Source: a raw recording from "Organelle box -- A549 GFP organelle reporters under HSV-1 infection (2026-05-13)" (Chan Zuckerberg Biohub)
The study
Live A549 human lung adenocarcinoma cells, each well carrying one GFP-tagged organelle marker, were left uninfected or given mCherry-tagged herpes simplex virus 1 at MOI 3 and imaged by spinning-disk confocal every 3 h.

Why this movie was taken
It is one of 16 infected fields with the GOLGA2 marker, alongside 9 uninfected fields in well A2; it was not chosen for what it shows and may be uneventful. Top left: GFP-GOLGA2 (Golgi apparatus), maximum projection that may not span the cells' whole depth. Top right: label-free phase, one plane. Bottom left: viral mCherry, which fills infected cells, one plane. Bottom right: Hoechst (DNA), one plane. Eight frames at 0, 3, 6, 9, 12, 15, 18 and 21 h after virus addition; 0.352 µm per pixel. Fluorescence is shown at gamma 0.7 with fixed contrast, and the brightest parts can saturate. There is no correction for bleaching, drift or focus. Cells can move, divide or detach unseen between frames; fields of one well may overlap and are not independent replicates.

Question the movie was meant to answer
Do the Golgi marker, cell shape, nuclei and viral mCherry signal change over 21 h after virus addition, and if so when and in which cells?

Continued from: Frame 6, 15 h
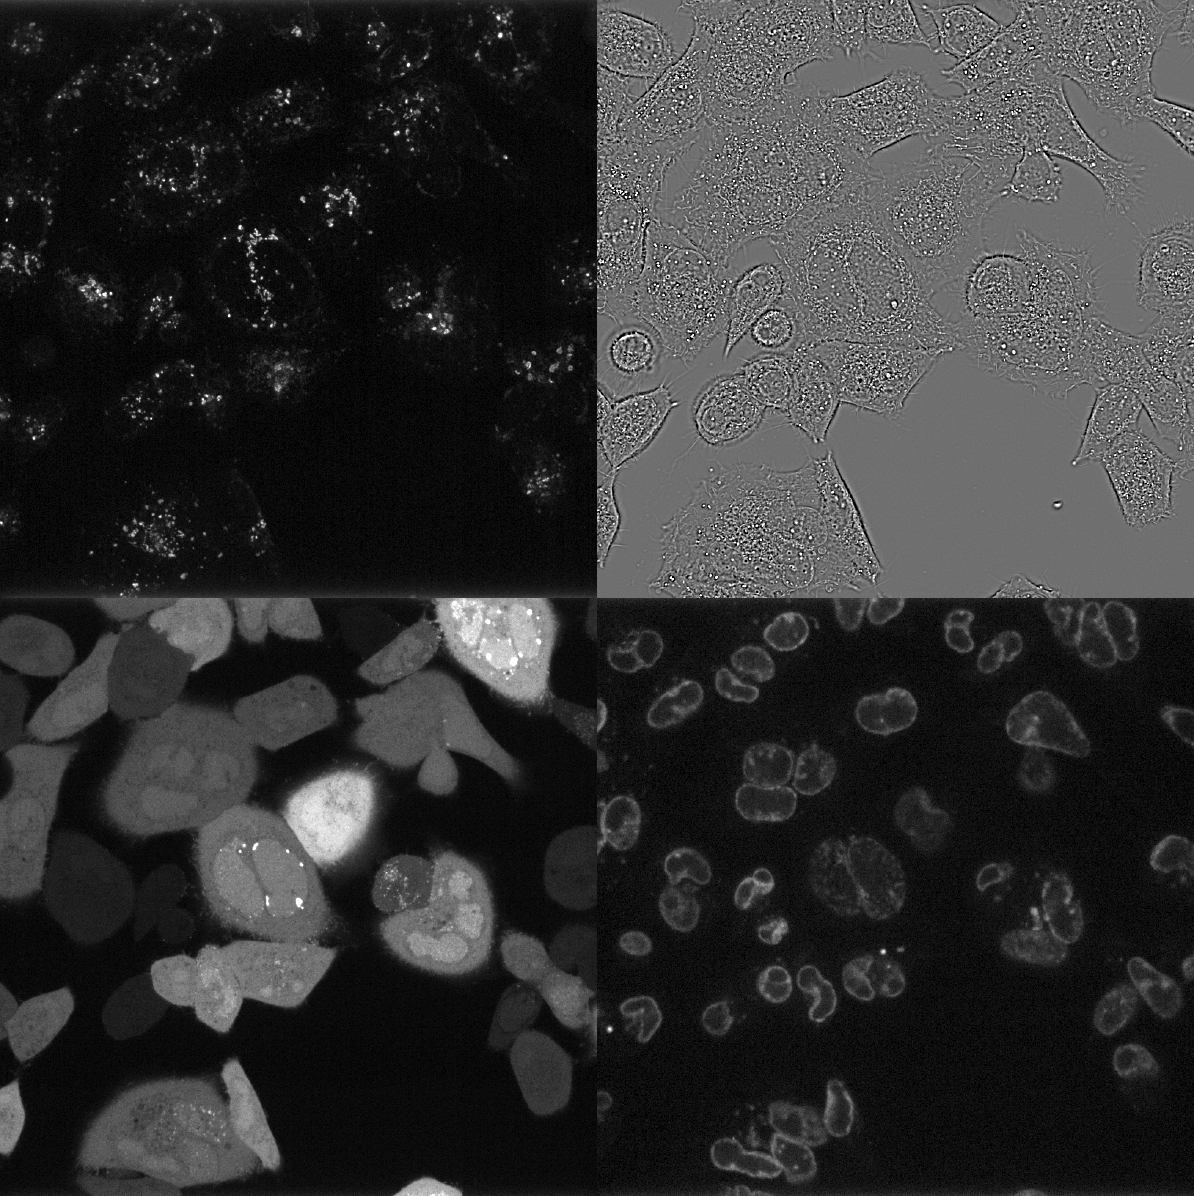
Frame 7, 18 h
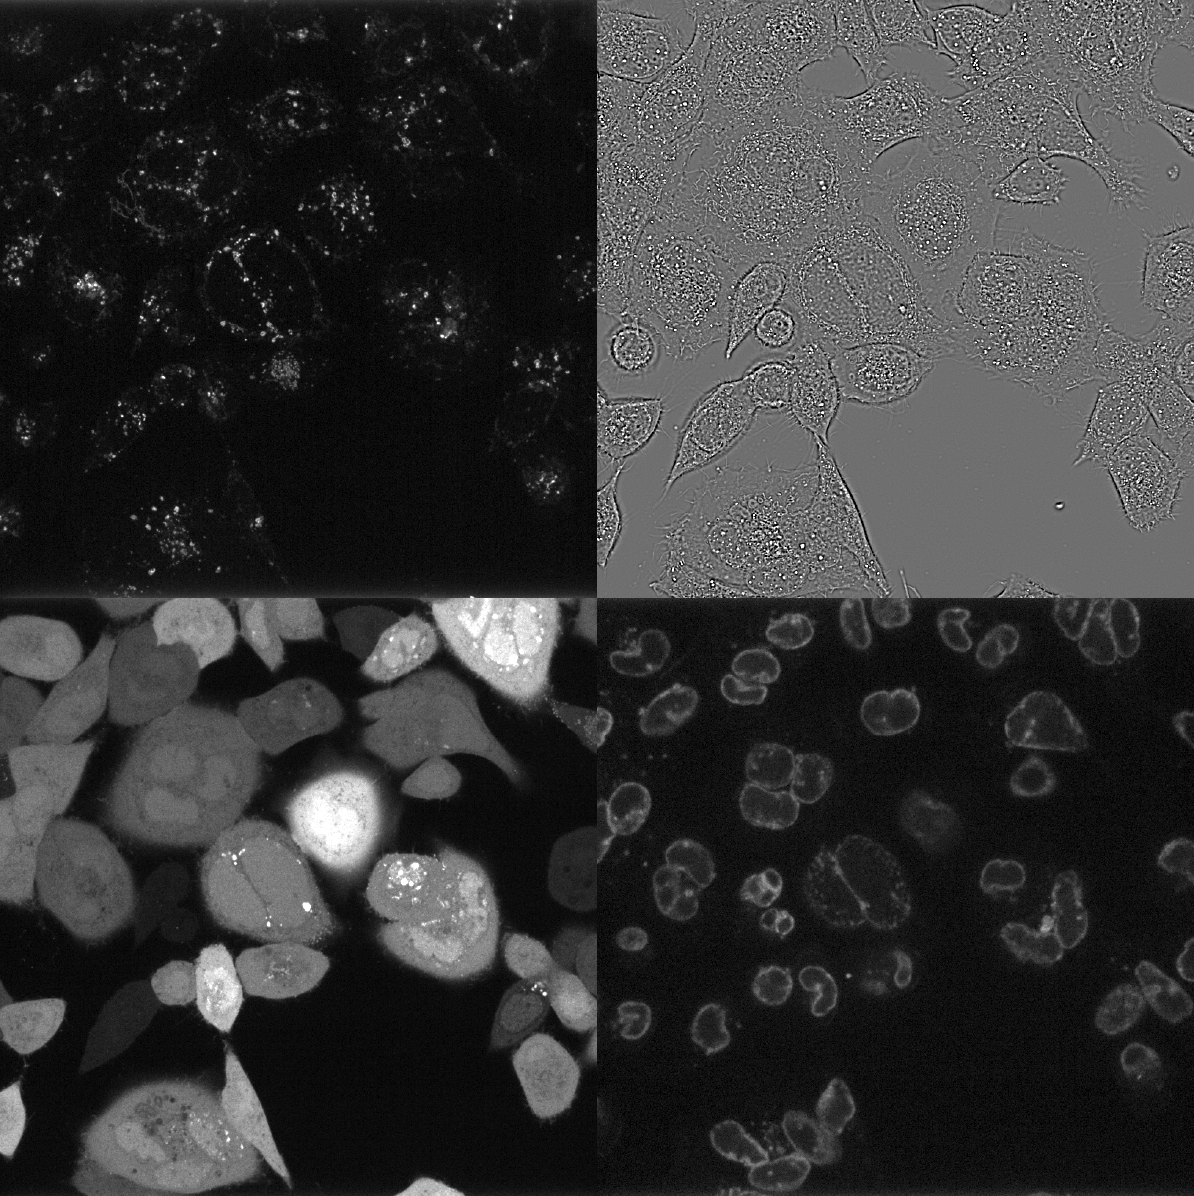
Mixing may be starting at the right of centre, while viral expression rises elsewhere. The speckled round cell that had stayed separate flattens against its curved neighbour; its mCherry, about half the neighbour's at 15 h, now matches it with no step across much of the former boundary. Their cytoplasms have probably begun mixing, although a rise in the round cell's own expression could give the same level. Its foci also enlarge. Near the lower centre, the middle of the three separate cells climbs to more than twice its neighbours' mCherry, and the binucleate cell, among the first to express, draws away and rounds.

The bright central cell rounds further as mCherry saturates, and its GOLGA2 spreads into finer puncta. In the upper-left syncytium, the loose band opens into puncta and fine, curved threads around the nuclei, perhaps Golgi-derived tubules or membranes along reorganised microtubules. The central syncytium's two nuclei have swollen to about twice their combined 6 h area and meet along a straight seam; GOLGA2 puncta now outline the pair and line that seam. In other work, HSV-1 nuclei also enlarge as replication compartments grow (PMC6832731).

The binucleate cell on the left brightens about fourfold while its brighter neighbour stays distinct, consistent with delayed infection, while some small rounded cells remain almost mCherry-negative.

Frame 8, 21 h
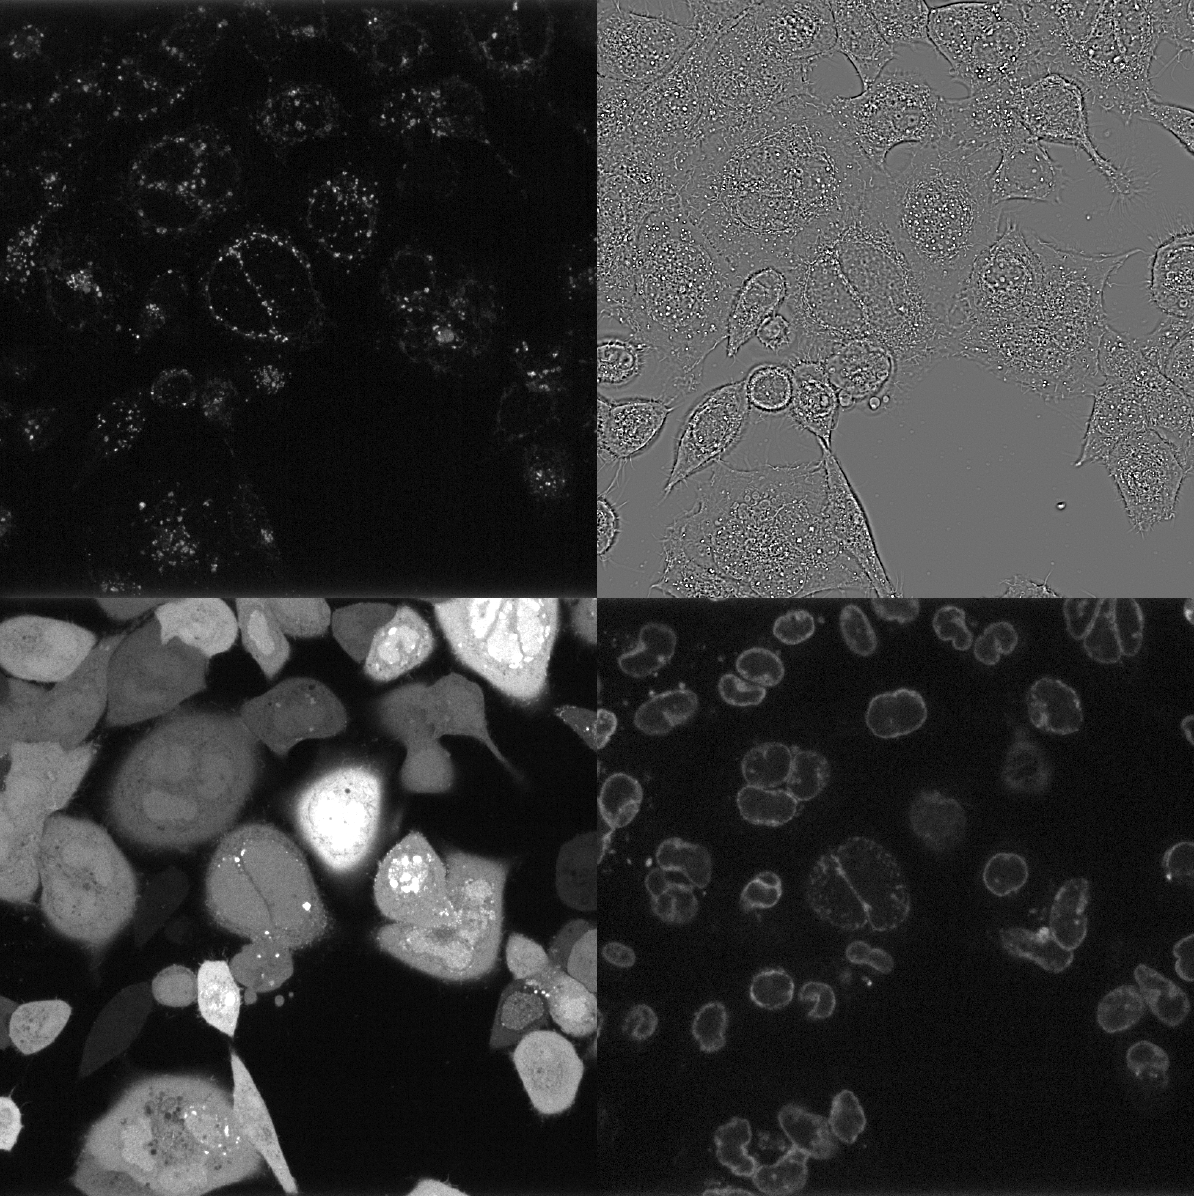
Contraction continues, while Golgi fragments settle around the nuclei. At the upper right, the larger of two touching cells draws in and its angular nucleus rounds up; the small cell below it now meets it across a broad neck. Their mCherry levels were already close at 15 h, while they looked separate, so the neck may be fusion but overlap or a change of focal level would look similar.

The speckled round cell right of centre rounds up again, with a distinct outline and slightly brighter mCherry than its curved neighbour, so any mixing between them is partial or unproven.

GOLGA2 puncta continue to trace the joint nuclear outline and the seam in the central syncytium, and now ring the nuclear region in the bright cell. The upper-left syncytium's threads have largely given way to puncta. What holds fragments there is not visible: other work reports microtubule networks dismantled by the viral protein ICP0 (PMC2882321), but also organising centres forming late at dispersed Golgi membranes in fibroblasts (PMC11265375).

Below the central syncytium, the binucleate cell that was among the first to express mCherry has contracted into a small round body with condensed nuclei, slightly dimmer mCherry and mCherry-containing blebs, suggesting injury or death. It touches the syncytium, so some mixing is possible, but blebbing and shrinkage are not explained by that.

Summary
HSV-1 infection progressively reorganised this A549 sheet, as viral gene expression, cell fusion and Golgi breakup overlapped. At 0-3 h, mCherry was undetectable and most cells kept a compact juxtanuclear GOLGA2 cluster; one dividing cell had dispersed its Golgi normally. By 6 h, a few cells expressed mCherry, their Golgi looked clumpier, and Hoechst thinned inside several nuclei, consistent with viral replication compartments pushing chromatin outward. Meanwhile cells retracted and some rounded, including mCherry-negative ones, whereas uninfected sheets kept spreading. From 9 h, expression rose unequally and neighbours probably fused, most clearly in the central and upper-left syncytia by 12 h and right of centre by 15 h. Viral envelope glycoproteins are the likely drivers. The central cells' Golgi formed one column between two nuclei, broke up at 15 h, and by 18 h traced their joint outline and seam as the nuclei swelled to about twice their 6 h area. Elsewhere, fragments became finer while remaining mostly perinuclear. Later contacts at the right of centre and upper right are uncertain as fusions, and an early-expressing binucleate cell was contracting and blebbing at 21 h.

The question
Yes, all four change, and uninfected fields support a link to infection. mCherry is absent at 0-3 h, first visible at 6 h in a minority, widespread by 12 h (about half the field's area) and still rising in many cells to 21 h. GOLGA2 shifts from compact ribbons to clumps at 6-9 h and puncta at 12-21 h, clearest in bright cells and syncytia: the largest clusters shrink from about 40 µm² to 10 µm², but stay near 40 µm² or above in two uninfected fields. Summed GOLGA2 signal falls to about a third, against little or no loss in those controls, so bleaching alone does not explain it. Retraction begins by 6 h, is not confined to mCherry-positive cells and partly reverses after 9 h. Hoechst becomes rim-weighted in about a fifth of measurable nuclei at 6 h and two-thirds or more from 12 h, against at most about 15% in controls; overall Hoechst dimming also occurs uninfected and is not a viral sign. A second infected field shows the same sequence. Limits are 3 h gaps, focus, one well per condition and reporter-negative cells whose infection status is unknown.

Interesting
1. The central syncytium's GOLGA2 column becomes a ring and seam around its swelling nuclei (12, 15, 18 h). Fragments may be held near the nuclear surface or simply confined as the nuclei fill the cell. The relocation is clear, its mechanism speculative. Tests: image microtubules and pericentrin, add nocodazole, and use a second Golgi marker to distinguish membrane from GOLGA2 movement.

2. Fusion is extensive, although cell fusion is reported to be rare in ordinary HSV-1 infection and syncytial variants map to gB, gK, UL20 or UL24 (PMC5962101). The virus could carry such a change, or these cells may favour fusion. Confidence is high for the central and upper-left syncytia, low for the cause. Tests: mix cells with different cytoplasmic labels, sequence those genes, block gD or gH, and compare strains.

3. Cells retract and some round without detectable mCherry (6 h), and some later respread (15 h). Uninfected cells do not retract like this, so early infection, neighbour signalling or the inoculum are likelier than imaging stress. Rounding is clear, its trigger unknown. Tests: stain ICP4, apply UV-inactivated virus, and transfer virus-depleted conditioned medium.

